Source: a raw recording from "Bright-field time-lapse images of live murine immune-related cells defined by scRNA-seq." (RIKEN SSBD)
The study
Single live mouse cells were filmed in bright field, then isolated by an automated cell picker and profiled by single-cell RNA sequencing, which gave each cell its type. One set covers three cell lines (T cell, leukemia, hematopoietic progenitor); the other covers primary blood CD4+ T, CD8+ T and B cells.

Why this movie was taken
It is one of many single-cell recordings, made so that each cell's images are paired with a sequencing-defined type; it was not chosen for any event. This cell was typed as the T cell line; the three lines were apparently imaged as a mixture (inferred from the file name). Greyscale transmitted light, Nikon Ti2-E, 20x objective, one focal plane; there is no fluorescent marker, and brightness depends on optical contrast and focus. 30 frames, 1 min apart, 0 to 29 min. The field is 32 x 32 µm, enlarged 4x to 0.08 µm per pixel, so fine detail is interpolated. Contrast is fixed; no frames were dropped or averaged. The crop appears to be re-centred on the cell in each frame, so travel cannot be measured. No treatment is recorded; medium, temperature and substrate are unknown.

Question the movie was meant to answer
What do the outline, size and internal texture of a single cell of this type look like in bright field, and do they change over 29 min?

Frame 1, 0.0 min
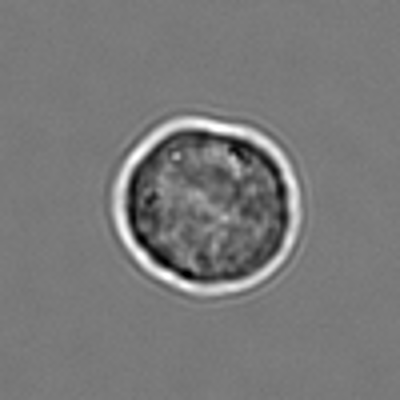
This is a single mouse T cell line cell, identified by its transcriptome only after filming. Cultured T lines are proliferating lymphoblasts, generally larger than resting blood T cells, with a big nucleus inside a fairly thin shell of cytoplasm holding mitochondria, vesicles and ribosomes. In lymphocytes generally, an actomyosin cortex under the membrane sets shape: even tension keeps an unattached cell round, while local contraction or actin assembly dents it or pushes out ruffles and blebs. With no stimulus recorded, the recording probes baseline behaviour: how stable size, outline and internal texture are over half an hour.

At the start the cell is rounded and unpolarised, roughly 13-14 µm across, with no leading edge, uropod or blebs. Its membrane looks intact, since the sharp refractive boundary is continuous and the interior keeps its contrast, which suggests a live cell. The outline is not a perfect circle: a shallow dip at one side and flatter stretches elsewhere suggest that cortical tension is slightly uneven. Small dense or refractile bodies near the periphery are probably vesicles, lipid droplets or mitochondria. The mottled centre probably includes the nucleus, but no nuclear envelope can be traced, so one frame cannot settle cell-cycle stage; no cleavage furrow is present.

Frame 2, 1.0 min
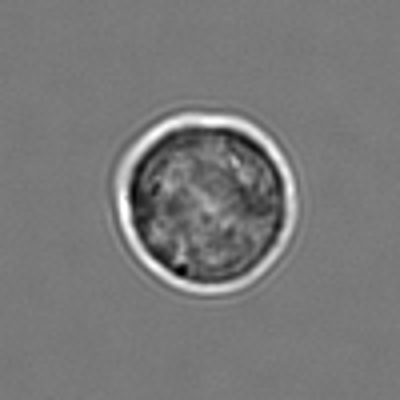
The cell evens out its cortex within a minute: the dipped stretch of the outline has moved outward and shortened to a barely concave one, and the flatter stretch opposite it has bowed outward, leaving a nearly circular cell of about the same size. Smoothing this fast fits small flattenings being pulled even by cortical tension as local actomyosin contraction relaxes, so the dip was probably a passing fluctuation rather than the start of polarity or a furrow. A roll of the unattached cell, turning the dip out of the profile, could look similar, but most of the interior pattern persists, turned by only about 6 degrees, so any roll was small.

Some contents are mobile too. The small refractile body near the periphery is no longer visible, the dense body beside the former dip has faded, and a compact dense body now stands out against the cortex on the far side, where the edge was already dark. Organelles probably moved by motor transport, cytoplasmic jostling or slight rotation, and a dense granule crossing the single focal plane can appear or vanish without being made or lost. The intact boundary and lack of blebs still fit a live cell.

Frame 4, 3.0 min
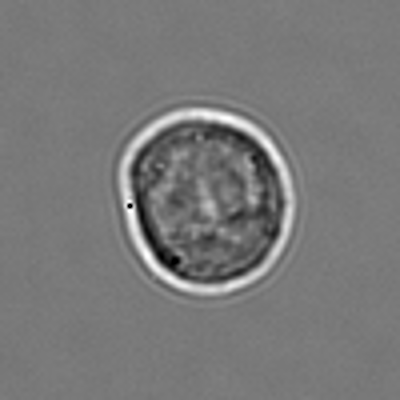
The cell is still shifting the balance of tension around its cortex rather than settling into a circle. A stretch that flattened at 2 min has rounded out again by 3 min, while the neighbouring stretch toward the dense body has flattened, leaving the cell about 10% longer than wide, roughly 14.3 by 12.8 µm. Its projected size barely changes, so this looks like redistribution of the same volume. Local actomyosin contraction and relaxation probably drive it. In-plane rolling is a poor explanation, because the blunt corner beside the flattening stretch hardly shifts while the interior turns by about 15 degrees in the last minute; out-of-plane rolling could still contribute. No front, uropod or bleb forms.

The compact dense body stays close to the same cortical region, moving slightly inward and then back, so it is probably a lasting granule or lipid droplet, held by crowded cytoplasm or cytoskeleton. The paler central streak and the surrounding mottling turn largely together, by about 20 degrees since 1 min, which suggests that much of the interior rotated while the cortical region and its granule lagged. The sharp black dot on the rim is probably a saturation artefact, not an organelle.

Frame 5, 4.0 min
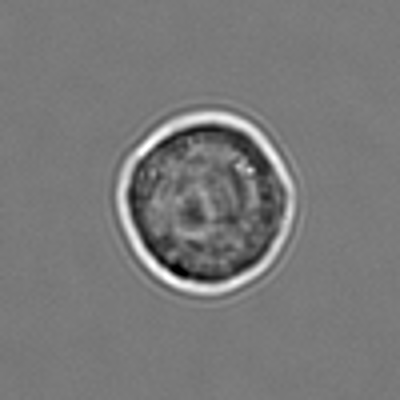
The cell keeps redistributing cortical tension, now at several places at once. The stretch beside the dense body that was flat at 3 min has bowed out again, while the opposite side and another stretch about a quarter-turn away have flattened, leaving blunt corners between them. Its projected size hardly changes and the slight elongation has roughly halved, so neither swelling nor sustained polarisation is evident. Patches of actomyosin probably tighten and relax within a minute, though rolling of an uneven cell could add to this. The corners have not extended into protrusions.

The dense body now lies tight against the cortex, still in the same region, which favours a lasting, loosely confined granule. On the far side, a pair of bright refractile bodies appears near where a small dark one lay. They may be vesicles or lipid droplets moving through focus, which can reverse their contrast, so new formation need not be invoked. The pale central streak persists beside a more distinct dark patch, possibly a nucleolus, though no nuclear envelope is resolved. The rim dot has vanished, supporting an artefact.

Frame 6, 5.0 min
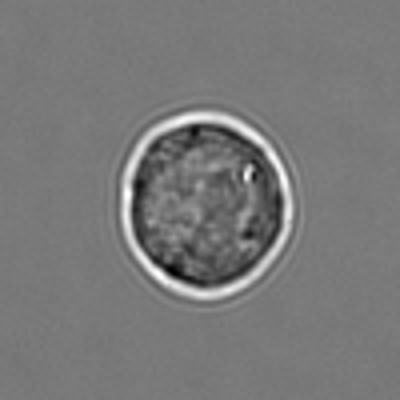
The cell relaxes the blunt corners it had a minute ago, so they were passing cortical fluctuations rather than the start of protrusions. Both corners have rounded off, and the cell has narrowed slightly across one axis while lengthening along the other. Its projected area is nearly unchanged, which fits a shift in cortical tension, probably from local actomyosin remodelling, better than swelling or shrinkage. Rolling of a slightly uneven cell would look similar.

The contents rearrange more than the outline does. The central pale streak and dark patch are gone, which weakens the nucleolus reading, although a nucleolus could have turned or drifted out of focus. The bright pair now appears as one refractile body with a dark edge, in nearly the same place, so it is probably a persistent vesicle or droplet cluster seen at a new angle or focus. The dense body keeps its cortical position but looks less compact, while another dark body sharpens on the refractile body's side of the cell. Internal movement with some rotation or focal drift could explain all of this.

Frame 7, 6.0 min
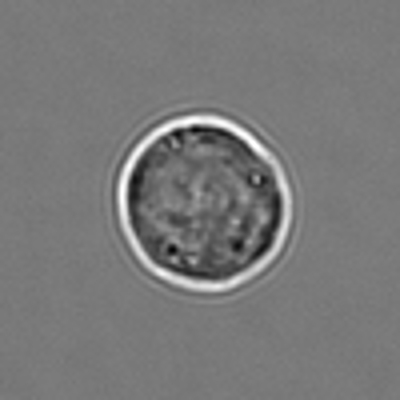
The cell loses much of the slight elongation of a minute ago and tightens or flattens new patches of its cortex. The stretch beside the refractile body has flattened into a very shallow dip ending in a blunt shoulder, and a second corner has formed on the lower margin. Projected area is about 5% smaller, within what focus could produce. Local actomyosin contraction probably drives this, though rolling of an uneven cell remains possible. Neither shoulder extends as a bleb or protrusion.

The dense body, if it is the same one, now stands about 1.5 µm inward of its cortical position, so it is less tightly held there than I suggested. The refractile body moves outward and the other dark body shifts a similar distance. All three turn in the same sense around the cell, but by different amounts, which suggests modest rotation plus independent organelle movement. The finer mottling no longer matches that of a minute ago, unlike in the earlier minutes, so much of the section in focus was replaced, by some out-of-plane rolling or focus drift. Small refractile bodies newly visible at the periphery probably came into view the same way.

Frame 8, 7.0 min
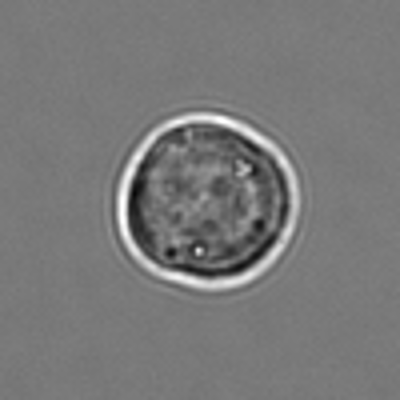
The cell relaxes the dip of a minute ago while a different patch of cortex pulls straight. The dip beside the refractile body has eased to a flat stretch, its shoulder has rounded and the neighbouring side has bowed outward, while a new flat, at most faintly concave stretch forms near the dense body. The cell is slightly wider across one axis, but the broader rim and the inner contour under part of it suggest some focus change, so this is not clear growth. Shifting actomyosin tension still fits; neither stretch deepens like a furrow.

The organelles do not turn together. The refractile body and the other dark body swing in the same sense around the cell, by roughly 1 and 2 µm, while the dense body barely moves. That weakens simple whole-cell rotation in the focal plane and favours local cytoplasmic flow or transport, although out-of-plane rolling could contribute. The refractile body again shows several bright spots, supporting a vesicle or droplet cluster.

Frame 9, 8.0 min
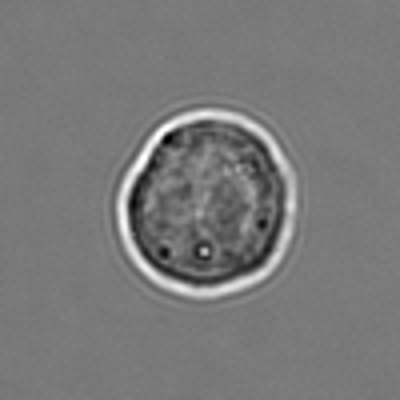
The cell again moves where its cortex is pulled in: the flat stretch near the dense body has bowed outward, and the one beside the refractile cluster has rounded, leaving a short flat just beyond it, while a shallow dip forms about a quarter-turn from that cluster and the lower flank flattens. It lengthens by roughly 1 µm along one axis and narrows slightly across the other, which fits redistribution of shape better than clear growth.

The dense body, the other dark body and a ringed refractile granule between them each shift only about 0.5 µm or so, and the interior pattern as a whole barely turns. That weakens rolling as the explanation for this outline change and favours local cortical remodelling, probably by actomyosin.

The refractile cluster stays put but breaks into fainter spots, probably as its vesicles or droplets spread or leave focus. A dark body appears against the cortex beside the new dip; whether it moved there or came into focus is unclear.

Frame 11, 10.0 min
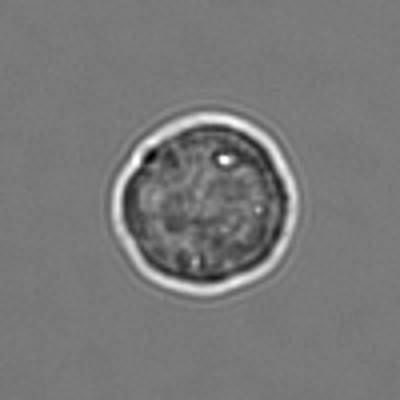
The cell gives up its slight elongation while its cortex stays restless. The dip of 8 min straightens by 9 min, and by 10 min a small notch sits beside the dark cortical body, with flatter stretches on the lower flanks. The two axes are now nearly equal and projected size hardly changes, so shifting actomyosin tension still fits better than growth or polarisation.

The dark body slides about 2 µm along the cortex over two frames, so it is a persisting structure that can travel beside the membrane. The refractile cluster becomes one intense body at 9 min, then moves almost 2 µm in the same sense around the cell. Its earlier fading was therefore probably a focus or orientation change rather than lasting dispersal. On the opposite side, the ringed granule loses its ring and drifts the other way, apparently toward a neighbouring dark body. These opposing movements suggest local transport or cytoplasmic flow on top of any rotation, although out-of-plane rolling could contribute.

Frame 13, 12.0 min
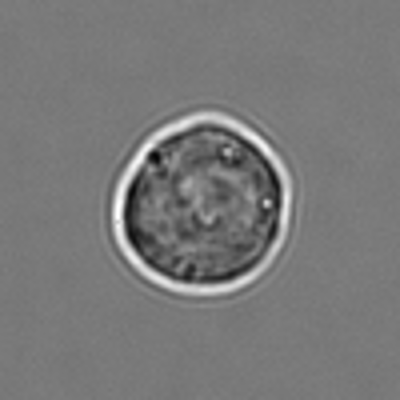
The cell smooths its notch within a minute and then draws parts of its cortex into straighter stretches, so by 12 min two flattened flanks meet at a blunt corner and a milder shoulder forms near the small refractile granule. The opposite half rounds out. Projected size hardly changes, so locally shifting actomyosin tension still fits; neither corner extends like a protrusion.

The dark cortical body stays within about 0.5 µm of its place throughout, so its earlier slide has paused, probably because cortex or crowded cytoplasm holds it. It also outlasts the notch, so the two need not be linked. The refractile cluster stays bright at 11 min, then fades with little displacement, favouring another focus or orientation change.

Across the cell, a refractile granule separates from its dark neighbour and moves about 1.5 µm inward by 11 min, while the neighbour ends against the cortex. Their earlier approach was therefore probably not stable docking. A faint bright spot deeper inside at 12 min may be the same granule. These unequal movements support local transport or flow, perhaps with some out-of-plane rolling.

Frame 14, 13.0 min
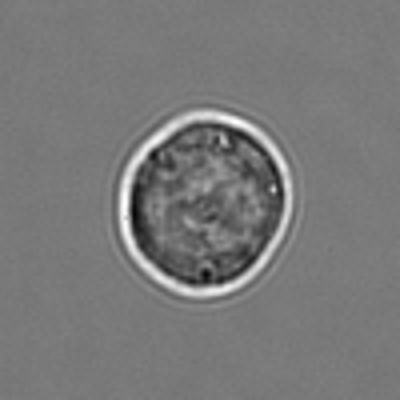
The cell probably turns slightly while continuing to reshape its cortex. The bright refractile body near the blunt corner, the small granule on its flank and the ringed dark body across the cell all swing the same way around the centre, each by about 1 µm or roughly 10 degrees. Such matched movement fits rotation of much of the cell better than separate organelle transport, so it adds weight to the rotation reading here, although a cytoplasmic swirl could do the same. The dark cortical body keeps its place but looks smaller, so it either slid against the turn or partly left focus.

The straight flank beside that body persists, slightly displaced in the same sense, so rotation may carry some of the outline with it. It cannot explain everything: the corner broadens, the shoulder by the small granule rounds off and a flank across the cell flattens. With little change in projected size, local actomyosin tension probably still contributes.

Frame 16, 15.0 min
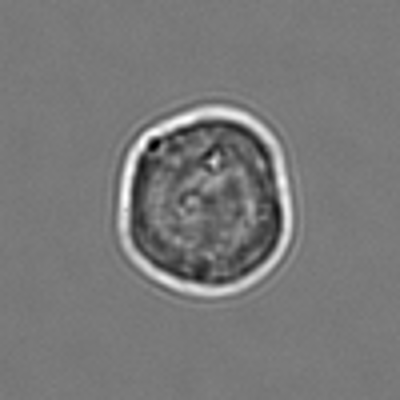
The cell now gathers its cortex into several straight stretches separated by blunt corners, so its outline is more polygonal than before. By 14 min the flank beside the dark cortical body sharpens and the cell lengthens slightly. By 15 min the edge dips shallowly next to that body, and the opposite flank flattens just inside a new shoulder. Projected size rises by at most about 5%, so uneven actomyosin tension remains likely. The corners do not extend, and no front, bleb or furrow forms.

The turn of the previous minute does not continue. By 14 min the small granule on the opposite cortex swings back by about 1.3 µm and the refractile body returns close to where it lay at 12 min, so the cell or its peripheral cytoplasm rocked rather than spun. The granule then fades. The dark cortical body darkens and enlarges, which suggests its shrinkage at 13 min was partly a loss of focus; it moves less than 1 µm and ends tucked into a corner, perhaps carried by the deforming cortex. The refractile cluster moves about 1.8 µm inward in two steps, which in-plane rotation cannot explain; local transport, flow or out-of-plane rolling could.

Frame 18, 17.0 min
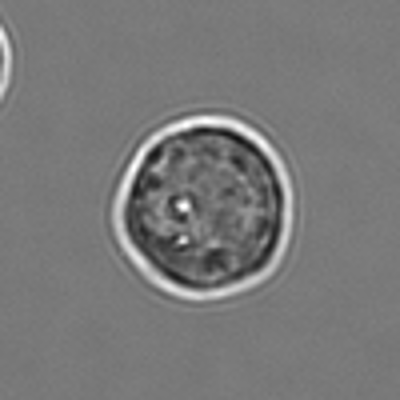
The cell relaxes its polygonal outline while its interior keeps moving. At 16 min the cortex is still uneven, with shallow dips beside the dark cortical body and along one flank; by 17 min these have smoothed, leaving a rounder cell with a blunt corner and two flatter stretches. Projected size barely changes, so shifting cortical tension still fits.

The refractile cluster moves about 2 µm past the centre side of the dark cortical body by 16 min, while a faint ringed granule near the centre brightens. If the bright pair at 17 min is the same two bodies, both then shift a further 2-3 µm together. Only two bodies can be matched by brightness and spacing, so a focus change swapping their appearance is possible. The cortical body moves only about 1 µm and back, arguing against rigid in-plane rotation; cytoplasmic flow or out-of-plane rolling is likelier.

What is probably a neighbouring cell's edge appears, well out of contact. Because the crop follows this cell, either cell may have moved.

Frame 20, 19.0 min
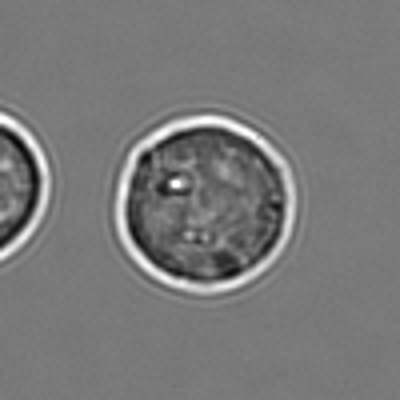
The cell sharpens two cortical corners by 18 min, then partly relaxes. One shoulder rises around a dark body pressed against the membrane, with shallow dips on either side, and a second forms across the cell. By 19 min the dips shallow and the lower half rounds. Projected size barely changes, so uneven actomyosin tension still fits. The second corner and the dark body just inside it shift in opposite directions along the cortex, so that organelle is probably not anchored to the bend.

The larger refractile body moves about 0.7 µm inward, then roughly 2 µm outward, ending beside what is probably the ringed dark granule. The smaller one fades to a faint pair in nearly the same place. This unequal movement favours local transport or flow over rigid rotation; contact between the granules is uncertain.

A neighbour, visible at 17 but not 18 min, lies about 5 µm away at 19 min, without contact. The corners preceded this appearance, so they need not be a response to it.

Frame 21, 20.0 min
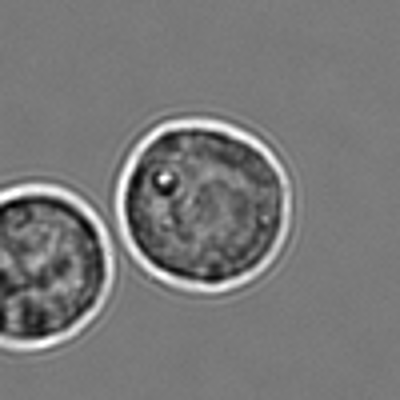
The cell relaxes the two corners of a minute ago and probably turns slightly, while a neighbour closes the gap between them from about 5 µm to roughly 1 µm. Both cells stay rounded, with no leading edge and no flattened interface, so drift in the medium explains this fast approach at least as well as crawling. Their halos meet, but membrane contact is not resolved.

The cell's cortex remains uneven: one flank straightens beside a blunt shoulder and a low bulge forms across from it, facing away from the neighbour, so neither is an obvious contact response. Several peripheral bodies, if matched correctly, swing the same way by about 1-2 µm, consistent with partial rotation. The refractile body instead moves about 1 µm outward and now sits within a dark ring, so the bright and dark bodies I treated as two granules may be one droplet or vesicle, or may overlap. A broad, smoother central area could be the nucleus, but no envelope is clear.

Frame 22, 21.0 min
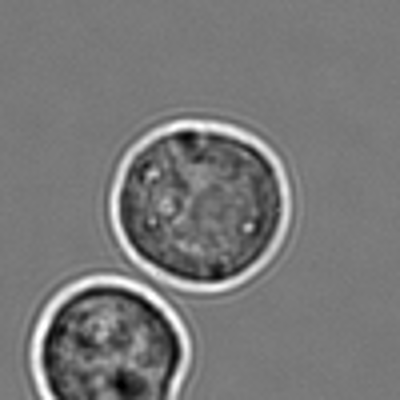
The cell relaxes its earlier bulge and straight flank into a smoother outline while a neighbour, presumably the same one, moves about 9 µm past it on nearly the heading of the minute before. A gap of roughly 1 µm remains, with no clear flattened interface, so lasting adhesion is not evident. That speed is within reach of crawling T cells, which average more than 10 µm/min in lymph nodes (PMC4865483). However, the neighbour's type is unknown, and leukocytes stimulated to crawl on flat surfaces elongate with a clear front and rear (PMC4865483), which this cell does not do, so drift of either cell remains at least as likely. The neighbour now has a concave flank narrowing away from this cell. This could be a tail, a constriction or a junction with a third cell; the rest lies outside the crop.

Inside, the large refractile body moves about 1 µm outward and dims, while the granule across the cell brightens and shifts about 1.5 µm, partly inward. A dark body near the lower cortex moves less and the other way around the cell, and most of the finer mottling no longer matches the minute before. That argues against rigid in-plane rotation and favours flow, transport, out-of-plane rolling or a focus change. The smoother central region persists with granules around it, as a nucleus excluding organelles would produce, though its envelope remains unresolved.

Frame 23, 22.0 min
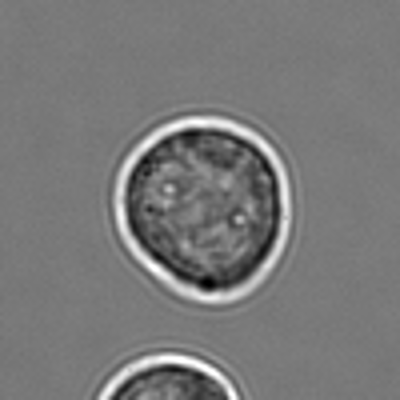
The cell pulls itself into a blunt teardrop while the neighbour separates from it, widening the gap from about 1 µm to nearly 4 µm. No membrane strand links them, which weakens the idea of stable adhesion. The neighbour's position relative to this cell changes by about 8 µm, again as compatible with drift as with fast crawling.

The cell lengthens by about 1 µm and narrows slightly, forming a corner at one end beside a straight, faintly dipped flank. That flank faces where the neighbour had been, so contact or local flow could have contributed, but similar flats formed without a neighbour and uneven actomyosin tension suffices. The dark body near the lower cortex moves about 1 µm outward into the corner and darkens, probably carried by the deforming cortex, with some focus change.

The granule across the cell moves another 1 µm inward. Of the refractile bodies on the opposite side, only one remains bright and cannot be matched confidently, so its route is unclear.

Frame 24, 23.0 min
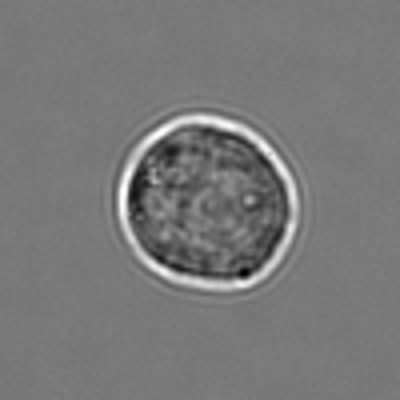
The cell probably rotates about its centre by roughly 20-25 degrees and carries its blunt teardrop outline with it. The dark cortical body moves nearly 3 µm around the cell, still lodged in a sharper corner, and the straight flank beside it tilts by about 20 degrees. The refractile granule nearby turns the same way by a similar angle, staying well inside the cortex, and the interior mottling matches that of a minute ago best when turned by the same amount. Granule, cortical body, texture and outline moving together favour turning of much of the cell over transport of one organelle.

The teardrop has not been drawn in: its longest diameter falls only from about 14.2 to 14.0 µm, and its long axis swings with the turn. Rotation does not explain a newly flattened upper flank, so shifting actomyosin tension probably continues. Across the cell, the single bright body gives way to several fine spots about 1.5 µm nearer the membrane. They may be one vesicle cluster seen at another focus or different granules.

The neighbour leaves the crop, so the brief encounter produced no lasting adhesion. The retained corner still does not extend as a protrusion.

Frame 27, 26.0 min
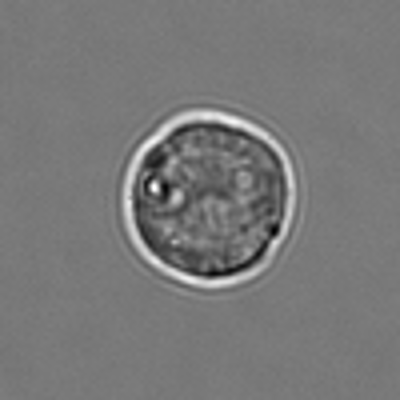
The cell rocks back and forth, so its rotation has no lasting direction. By 24 min it undoes much of the previous minute's turn: the dark cortical body and the refractile granule nearest it swing back by about 15-25 degrees, the cluster across the cell by about 5, and the corner and flank of the outline go with them. By 25 min all three reverse again, turning by roughly 25-35 degrees, together enough to suggest turning of much of the cell. To 26 min the bodies on both sides instead shift the same way across the cell, with unequal focus changes. That fits out-of-plane rolling better than spinning in the plane, although cytoplasmic flow could contribute.

The cortex keeps changing as well: a sharper corner and straight flanks at 24 min largely round off by 25 min, then two shallow dents form by 26 min, each less than 0.2 µm deep, probably through local actomyosin tension. The cortical body goes from the corner to the edge of a dent, so it is not tied to an outward bend.

The cluster resolves as two refractile bodies again, supporting separate vesicles or droplets that change appearance with focus.

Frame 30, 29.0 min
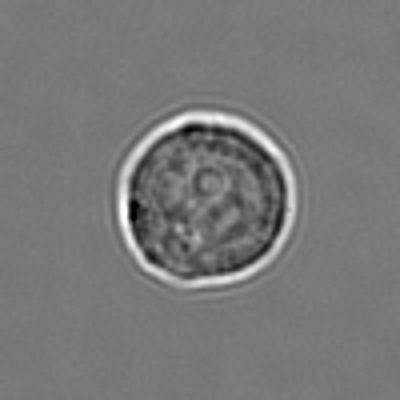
The cell first turns, then probably rolls far enough to replace most of what lies in the focal plane. By 27 min the dark cortical body, the refractile body across the cell and two smaller granules all swing the same way by roughly 15-25 degrees, which fits rotation of much of the cell. By 28 min they no longer move together: the cortical body slips partly back while the lowest granule keeps going. At 29 min the strong refractile body is gone, dark bodies mark other parts of the cortex and the mottling no longer matches the minute before. A large out-of-plane roll explains this more simply than many organelles moving separately, perhaps with some focus change, but identities are lost. A ringed body about 2 µm across near the centre could be a vesicle or a nucleolus.

The cortex lengthens the cell by about 0.6 µm at 27 min, rounds it at 28, then forms new blunt corners. Over 29 min the cell therefore stayed intact, rounded and between 13 and 14 µm across, without clear growth, lasting polarity, blebbing or division, while its outline and internal texture kept fluctuating.

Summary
This T-line cell behaves as a rounded, unattached-looking lymphoblast whose cortex keeps a nearly constant overall size while its tension shifts locally. Without a marker, actomyosin is the probable rather than demonstrated cause. From 0 to 12 min, flat stretches, very shallow dips and blunt corners form and mostly relax within one to three minutes. The outline is more polygonal at 15 min, rounder by 17 min and teardrop-shaped at 22 min, but no corner becomes a protrusion.

Inside, refractile and dark bodies, probably vesicles or lipid droplets, move by about 1-3 µm between some frames. Unequal or opposing movements, as at 7 and 10 min, suggest transport or cytoplasmic flow. Matched turns at 13, 23-25 and 27 min suggest rotation of much of the cell, and turns that are undone at 14 and 24 min show that it rocks rather than spins. The focal section is largely replaced at 6, 20-21 and 29 min, probably by out-of-plane rolling with some focus change. A neighbour moves past at about 8-9 µm per minute from 19 to 22 min, on a nearly straight path and within about 1 µm at 20-21 min, and leaves the crop by 23 min with no lasting adhesion evident. Drift explains this at least as well as crawling.

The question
The movie answers partly. The outline is a continuous, rounded boundary 13-14 µm across, with changing flats and corners (0, 6, 15, 22 and 29 min). Inward dips are less than about 0.2 µm deep, below one original pixel, so the flattening is firmer than any true indentation. Size shows no clear trend: diameter varies by only about 0.2 µm around 13.5 µm, 0 and 29 min nearly match, and axis changes of up to about 1 µm are transient. Texture is mottled, with mostly peripheral granules and sometimes a smoother centre that may be nucleus (20-21 min). It changes continually, most strongly at 6, 20-21 and 29 min, but in one focal plane rolling and focus drift cannot be separated from real reorganisation. One cell cannot show what is typical of the type or distinguishes it from the other lines. Two other cells typed as this line already differ: one has a steadier internal pattern and deeper dents, the other is much more granular with an irregular edge.

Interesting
1. The cortex deforms and recovers within minutes while the cell stays unpolarised. This could reflect actomyosin fluctuations in an unstimulated cell, and at 3 and 8 min the outline changes without a matching turn of the interior. I am confident of the shape changes, much less of the cause. Faster imaging with an F-actin or myosin reporter, with and without a ROCK or myosin inhibitor, would test it.

2. The cell seems to turn, reverse (14, 24 and 25 min) and roll. Passive tumbling on weak adhesion is likely; active cortical or cytoplasmic flow is possible. Another T-line cell recorded the same way kept its internal pattern better from minute to minute, so such turnover is not inevitable in these recordings, though focus stability may differ. Confidence is moderate for turning, low for cause. Three-dimensional tracking of nucleus and membrane beside fixed cells and beads, on adhesive and non-adhesive surfaces, would separate these.

3. A prominent refractile body sits within a dark ring at 20 min, and similar bodies alternate between one spot and several. It could be a lipid droplet or a vesicle cluster; identity is uncertain, and focus may explain the splitting. Neutral-lipid and lysosomal dyes with z-stacks would distinguish them.

